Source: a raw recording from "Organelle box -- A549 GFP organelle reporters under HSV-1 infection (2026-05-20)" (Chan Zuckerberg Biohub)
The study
Live A549 human lung adenocarcinoma cells, each well carrying one GFP-tagged organelle marker, are filmed uninfected or infected with mCherry-tagged herpes simplex virus 1 (HSV-1) at MOI 3, to build a collection of organelle behaviour with and without infection.

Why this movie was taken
It is one of 9 fields of the uninfected control (well A3) for the LAMP1 marker; 15 infected fields come from well B3. Nobody chose it for what it shows. Four panels show one field: top left, GFP-LAMP1 (lysosomes), a maximum projection that may not span the cells' whole depth; top right, label-free phase; bottom left, the virus's mCherry channel; bottom right, Hoechst (DNA). The last three are single planes. Spinning-disk confocal, 0.349 µm per pixel, 8 frames at 0 to 21 h, every 3 h, timed from when virus was added to the infected wells; this well received none. Cells can move, divide or detach unseen between frames. Fluorescence has gamma 0.7 and fixed contrast, and the brightest parts can saturate. Bleaching, drift and focus are uncorrected. Fields of one well may overlap and are not independent replicates.

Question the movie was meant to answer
Without virus, how do the LAMP1 signal, cell shape and cover, nuclei and the mCherry channel look over 21 h, as a baseline for the infected wells?

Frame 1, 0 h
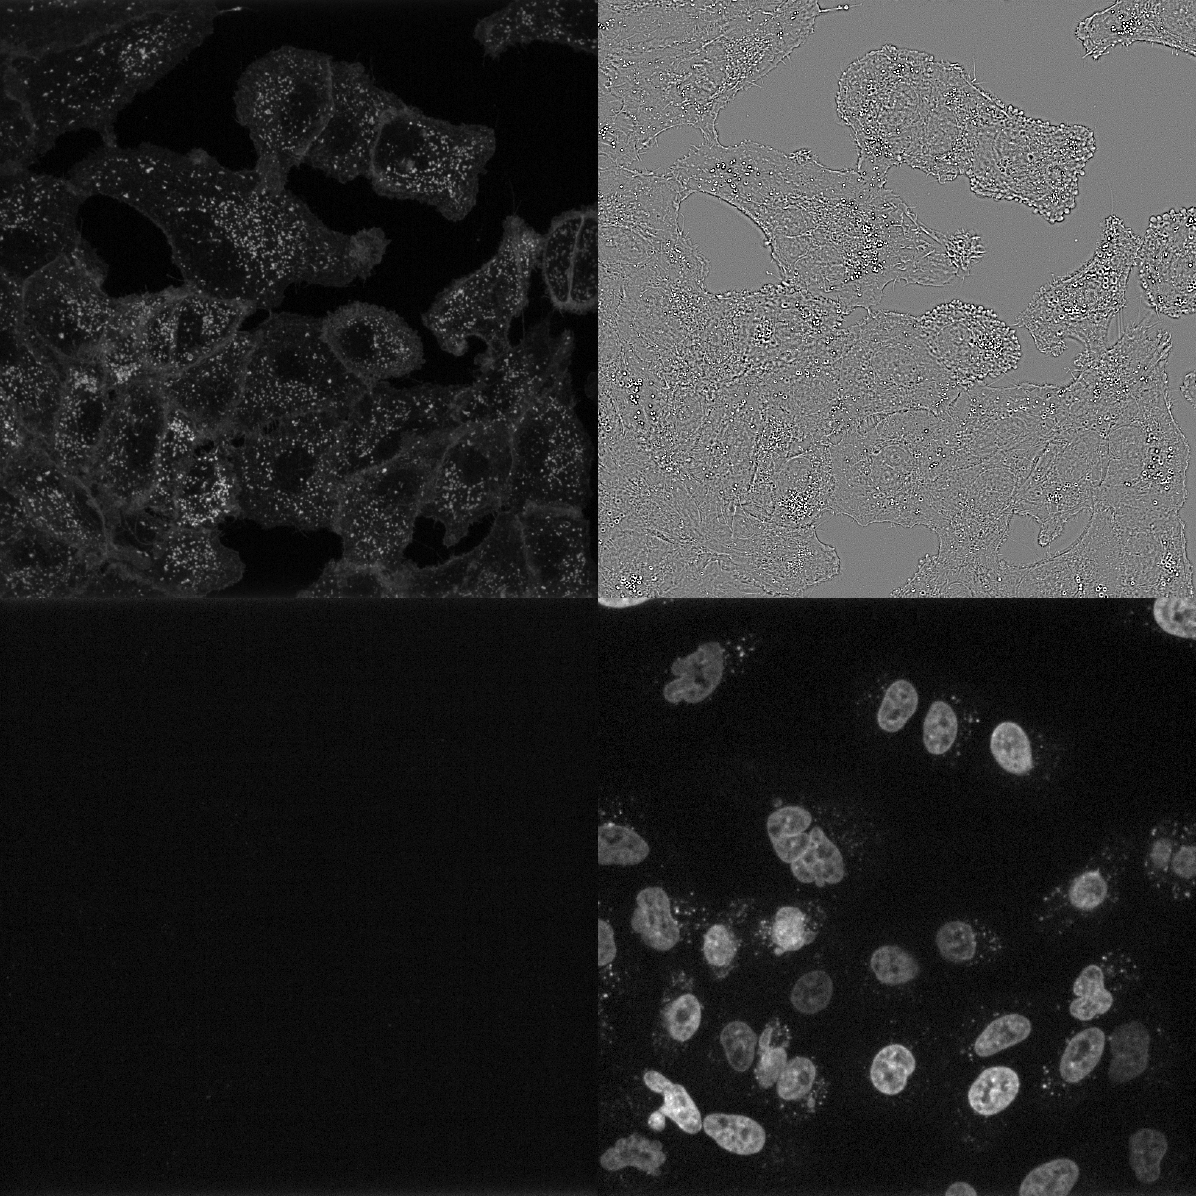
These A549 cells are an epithelial-like lung adenocarcinoma line that spreads, crawls and divides on the substrate. GFP-LAMP1 is a heavily glycosylated membrane protein of late endosomes and lysosomes, the acidic compartments that digest endocytosed and autophagic cargo. Motors carry these along microtubules, inward toward the nucleus or outward to the periphery, depending partly on nutrients. HSV-1 could disturb this traffic, nuclear architecture and adhesion, so this virus-free well shows what the cells do on their own.

At the start, the cells hold many discrete LAMP1 puncta, dispersed through most cells but denser beside some nuclei. Faint LAMP1 along cell borders probably reflects the plasma membrane pool, perhaps raised by overexpression. The cells form a nearly continuous sheet below and looser groups above, with open substrate to move into. Several cells have beaded, blebby margins, so some surface activity or stress exists without virus. A rounded pair at the right edge, split by a LAMP1-marked boundary with a nucleus on each side, has probably just divided. Most nuclei are in interphase, with dark nucleoli; several are lobed, and one large cell has a multilobed or multiple nucleus, a pre-existing irregularity to remember when judging infected nuclei. Hoechst specks beside nuclei may be dye trapped in acidic lysosomes. The mCherry channel is dark, as expected.

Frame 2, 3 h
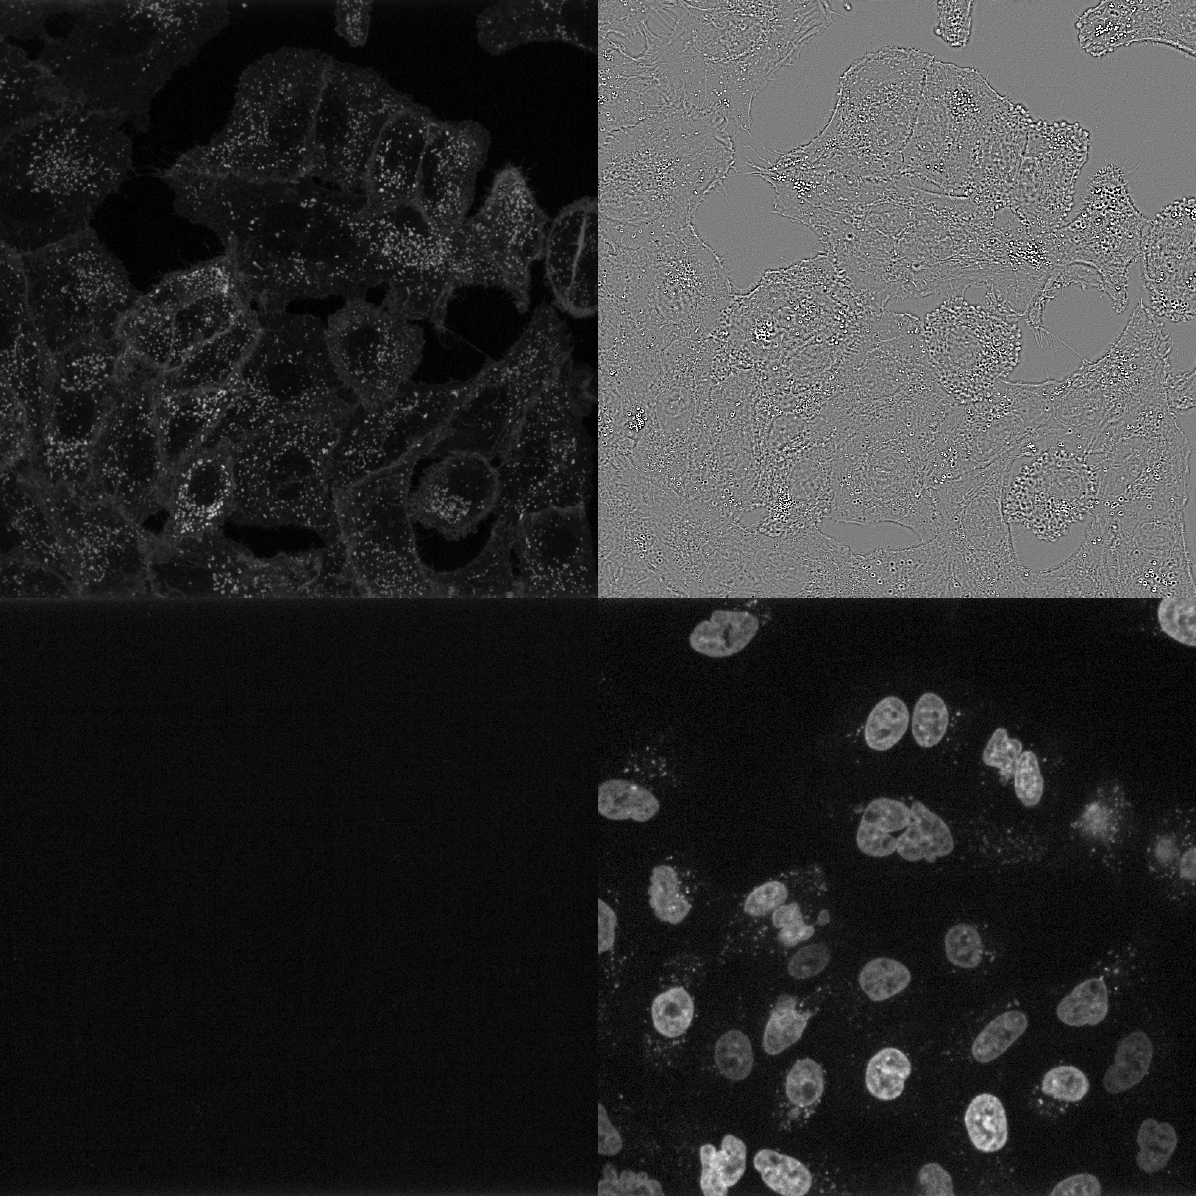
Without virus, the cells are crawling, rearranging and apparently dividing. The large cell with the multilobed nucleus has moved roughly 35 µm to join the upper group, narrowing the gap between them. Its nucleus travelled intact, and its LAMP1 lysosomes remain clustered on the leading side, probably around the microtubule-organizing centre.

In that group, one large nucleus has been replaced by two smaller, crumpled ones about 13 µm apart and separated by a LAMP1-marked border, so the cell probably divided unseen. Adhesion changes both ways: one formerly spread cell in the lower sheet has rounded up with a beaded margin, while the oval blebby cell has extended a broader rim. Rounding and blebbing therefore occur without infection; whether this cell is stressed or merely contracting is unclear. The smeared nucleus near the right edge probably lies out of plane in a thickened cell.

Beside a bright, lobed nucleus in the lower sheet lies a small separate Hoechst-stained body, probably a micronucleus. The rounded pair at the right edge has not respread, weakening my recent-division reading. LAMP1 remains punctate, and mCherry stays dark.

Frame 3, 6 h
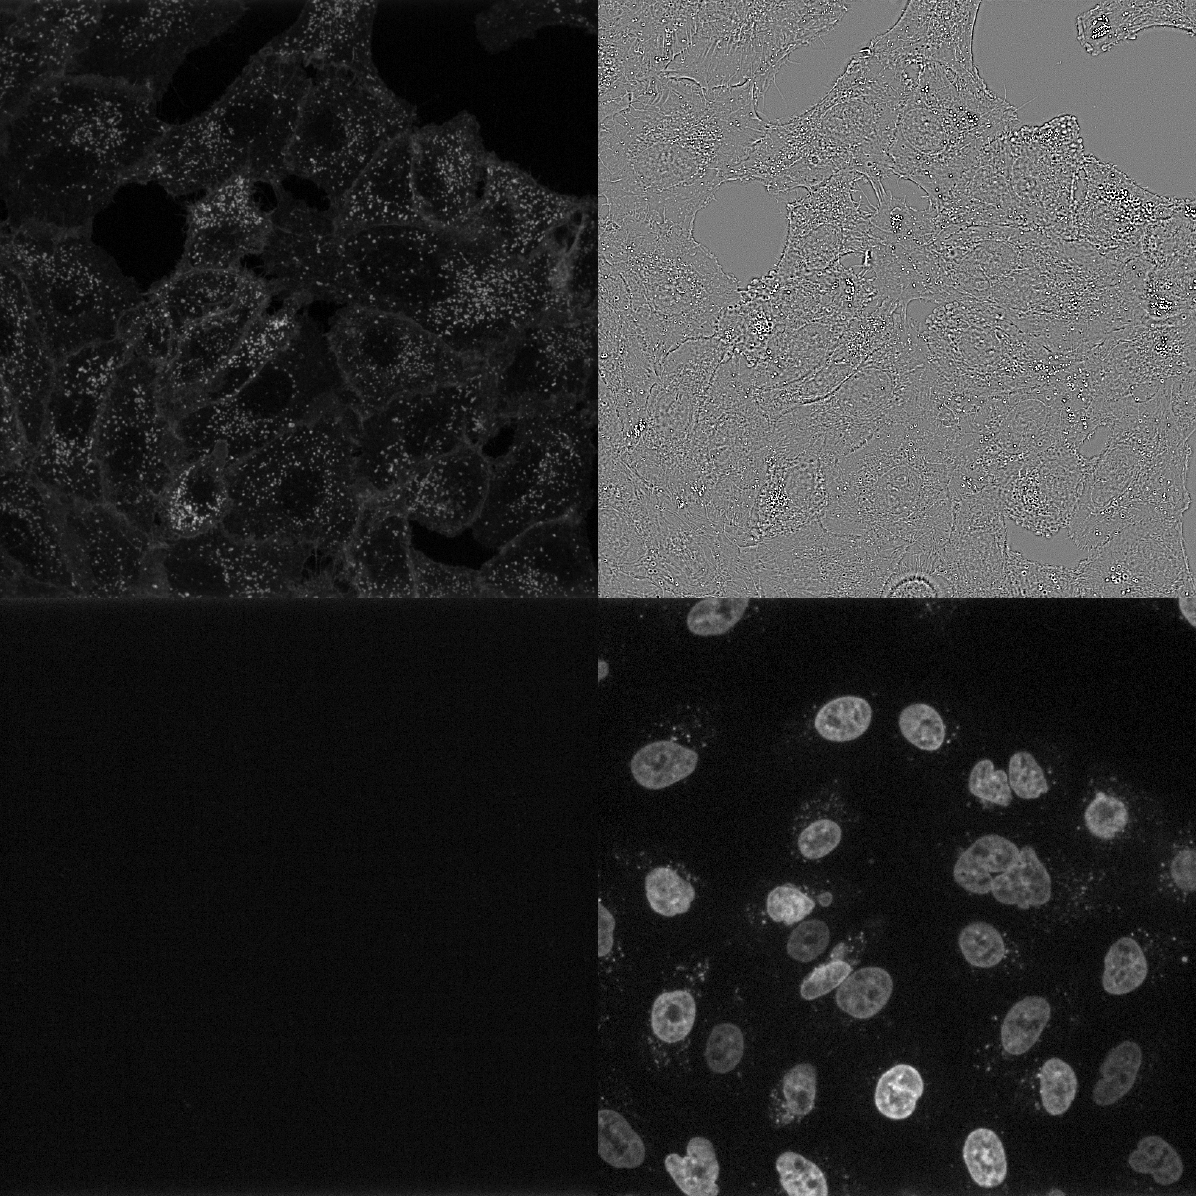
Over these three hours the cells have spread and migrated into much of the open substrate, turning the loose groups into a nearly continuous sheet with a few residual holes; cover has risen to about 88% of the field. The large multilobed cell has moved almost another 40 µm, its lysosomes still massed on the leading side, consistent with a sustained front-rear polarity.

The two nuclei I attributed to an unseen division are still about 13 µm apart but less crumpled, as expected for daughters rebuilding interphase nuclei side by side, though this is not proof of mitosis. The smeared nucleus near the right edge is now sharp, probably because its cell has flattened. Both blebby cells in the lower sheet are flatter and contact neighbours, so their rounding was reversible and argues against cell death. Neighbours now abut the right-edge pair and it lies partly outside the field, but a bright LAMP1-marked boundary and a dim, out-of-plane nucleus remain there, so I cannot say that it has respread.

One lobed nucleus has become compact, with a probable micronucleus still beside it, another virus-free irregularity. LAMP1 stays punctate and mCherry dark.

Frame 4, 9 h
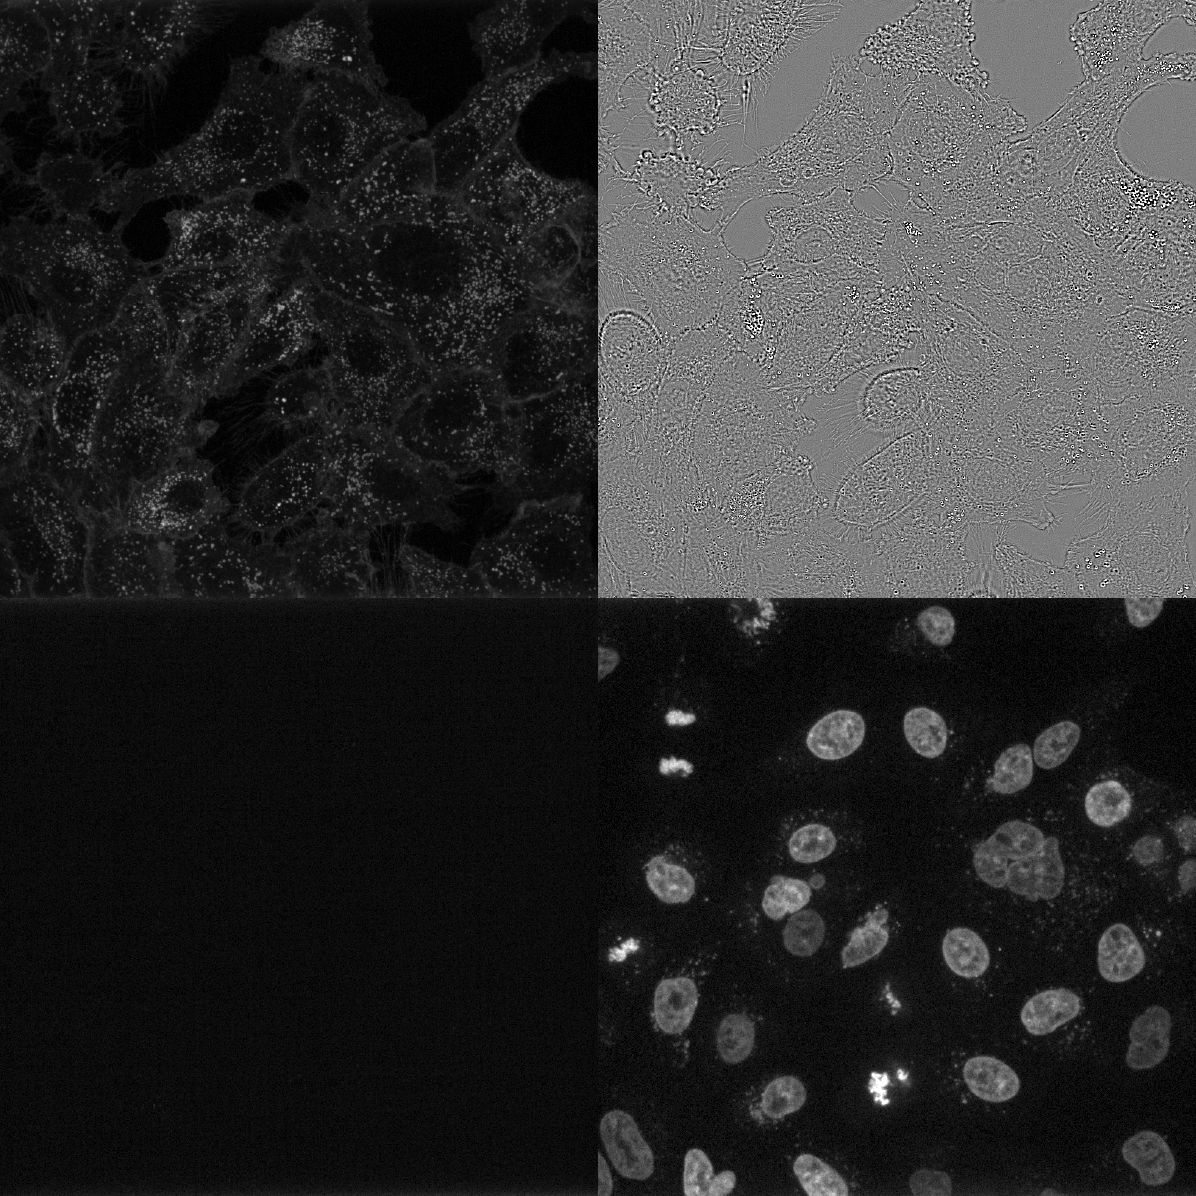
Five cells are now in mitosis, so this uninfected layer is proliferating. In the upper-left cell, two parallel chromatin plates about 17 µm apart and two blebbing halves mark late anaphase or telophase, with cleavage well advanced. Its LAMP1 lysosomes look unequally shared, roughly 30 puncta in one half against 10 or so in the other, although the projection may miss some depth. Four other cells hold condensed, unseparated chromosomes. One has a ring typical of prometaphase; another, probably descended from the bright nucleus of 6 h, has a detached clump, suggesting unaligned chromosomes. Five at once may be chance, partial synchrony or slowed mitosis, for instance from imaging stress.

The dividing cells have pulled back their margins, leaving LAMP1-marked retraction fibres across new gaps. Rounding and lost cover are therefore not specific to infection; at least some blebbing accompanies division. LAMP1 lysosomes stay discrete.

The presumed daughters are now about 18 µm apart with smoother nuclei. The multilobed cell has slowed to roughly 7 µm of movement, its lysosomes still on one side. The micronucleus persists, and mCherry stays dark.

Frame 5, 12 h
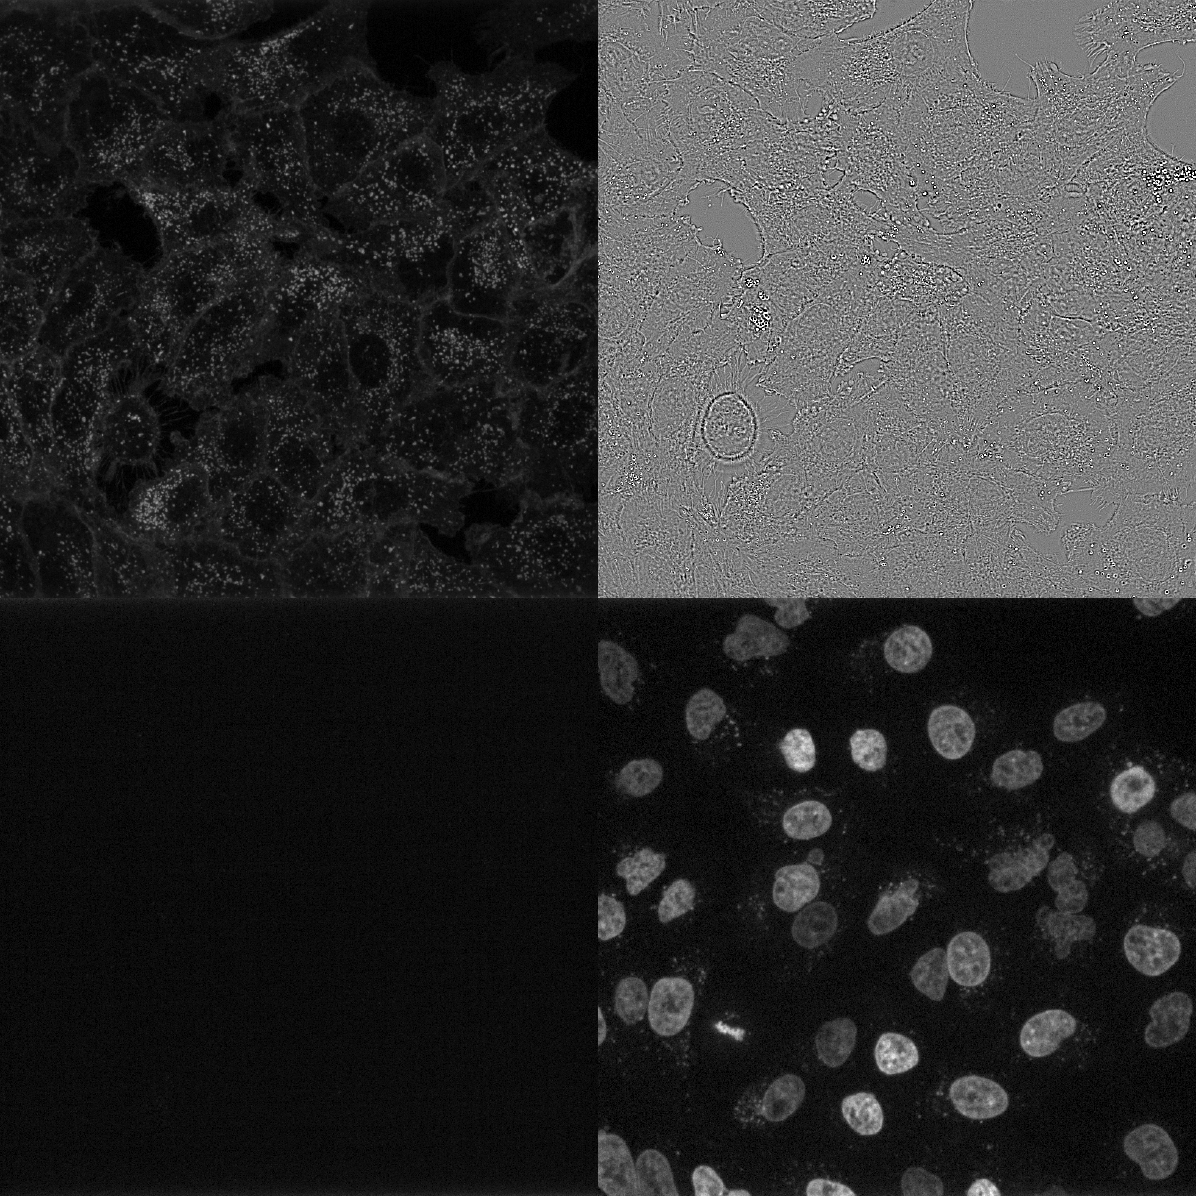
The cells have mostly finished the 9 h mitoses and are respreading, so cover is recovering, to about 94%. None of the five mitotic figures remains. Near the cell with the detached chromosome clump lie two compact, bright nuclei about 24 µm apart, probably its daughters, with no obvious micronucleus. This weakens my suggestion of slowed mitosis, although unseen detachment is possible. The cells have closed much of the upper gap and the lower-centre hole. A similar bright pair has replaced a large interphase nucleus of 9 h, so that cell probably divided entirely between frames. One newly rounded cell holds an edge-on metaphase plate, anchored by LAMP1-marked retraction fibres.

The large cell's multilobed nucleus has become at least three separate, dim, irregular masses. New LAMP1-marked borders meet between them, and its single lysosome field is now split into clusters, one beside each mass. A multipolar division with cytokinesis probably occurred, as is known in polyploid cancer cells [PMC6721694], but nuclear fragmentation or overlap with neighbours cannot be excluded.

LAMP1 lysosomes remain discrete, the micronucleus persists and mCherry stays dark.

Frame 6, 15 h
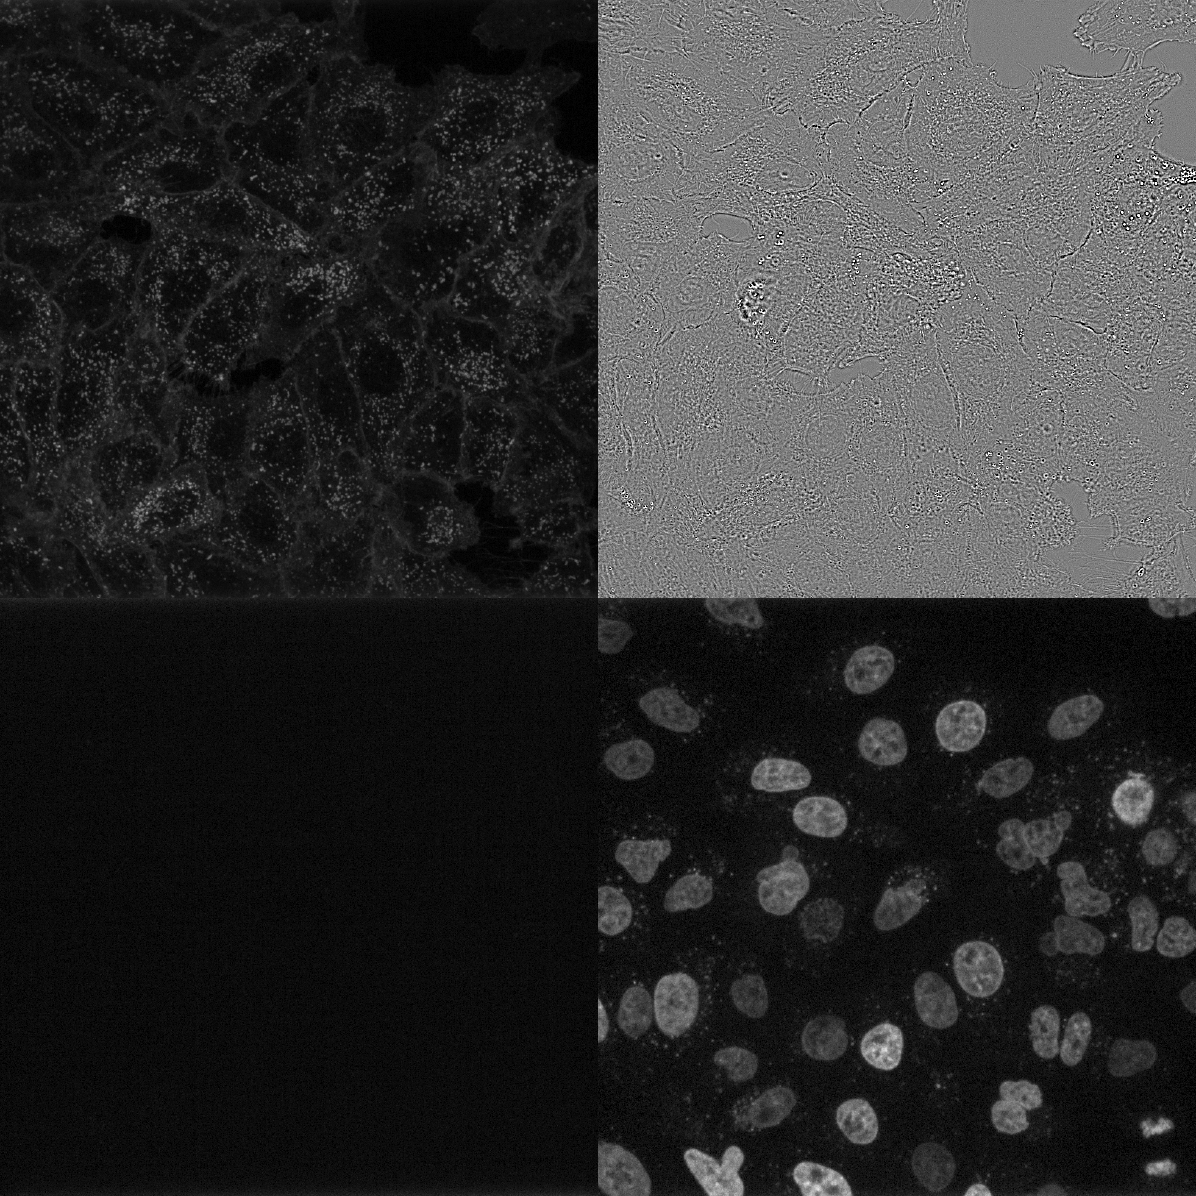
The layer keeps dividing without virus, and mitosis again finishes within one interval. Two small, dim nuclei about 24 µm apart have replaced the 12 h metaphase plate, and the cells have filled the space around it, so that cell probably divided and its daughters respread; this further weakens my slowed-mitosis idea. At the lower right, a cell that was in interphase now holds two parallel chromatin plates about 14 µm apart, in late anaphase or telophase. It borders an enlarged gap crossed by LAMP1-marked fibres. Nearby, at least two large nuclei have been replaced by close pairs, probably unseen divisions; a third has become bilobed.

The upper bright pair has separated to about 38 µm, with larger, dimmer nuclei, consistent with decondensing chromatin. The suspected multipolar products remain separate, sharper but still lobed, so the defect persists. Several of their lysosomes now look larger and dimmer than at 12 h, while LAMP1 borders beside them stay sharp, so these lysosomes may be fusing or swelling, though a focus change could contribute.

One dim nucleus near the micronucleated one has turned patchy, from damage or focus. The upper-left hole has shrunk, LAMP1 lysosomes stay discrete and mCherry stays dark.

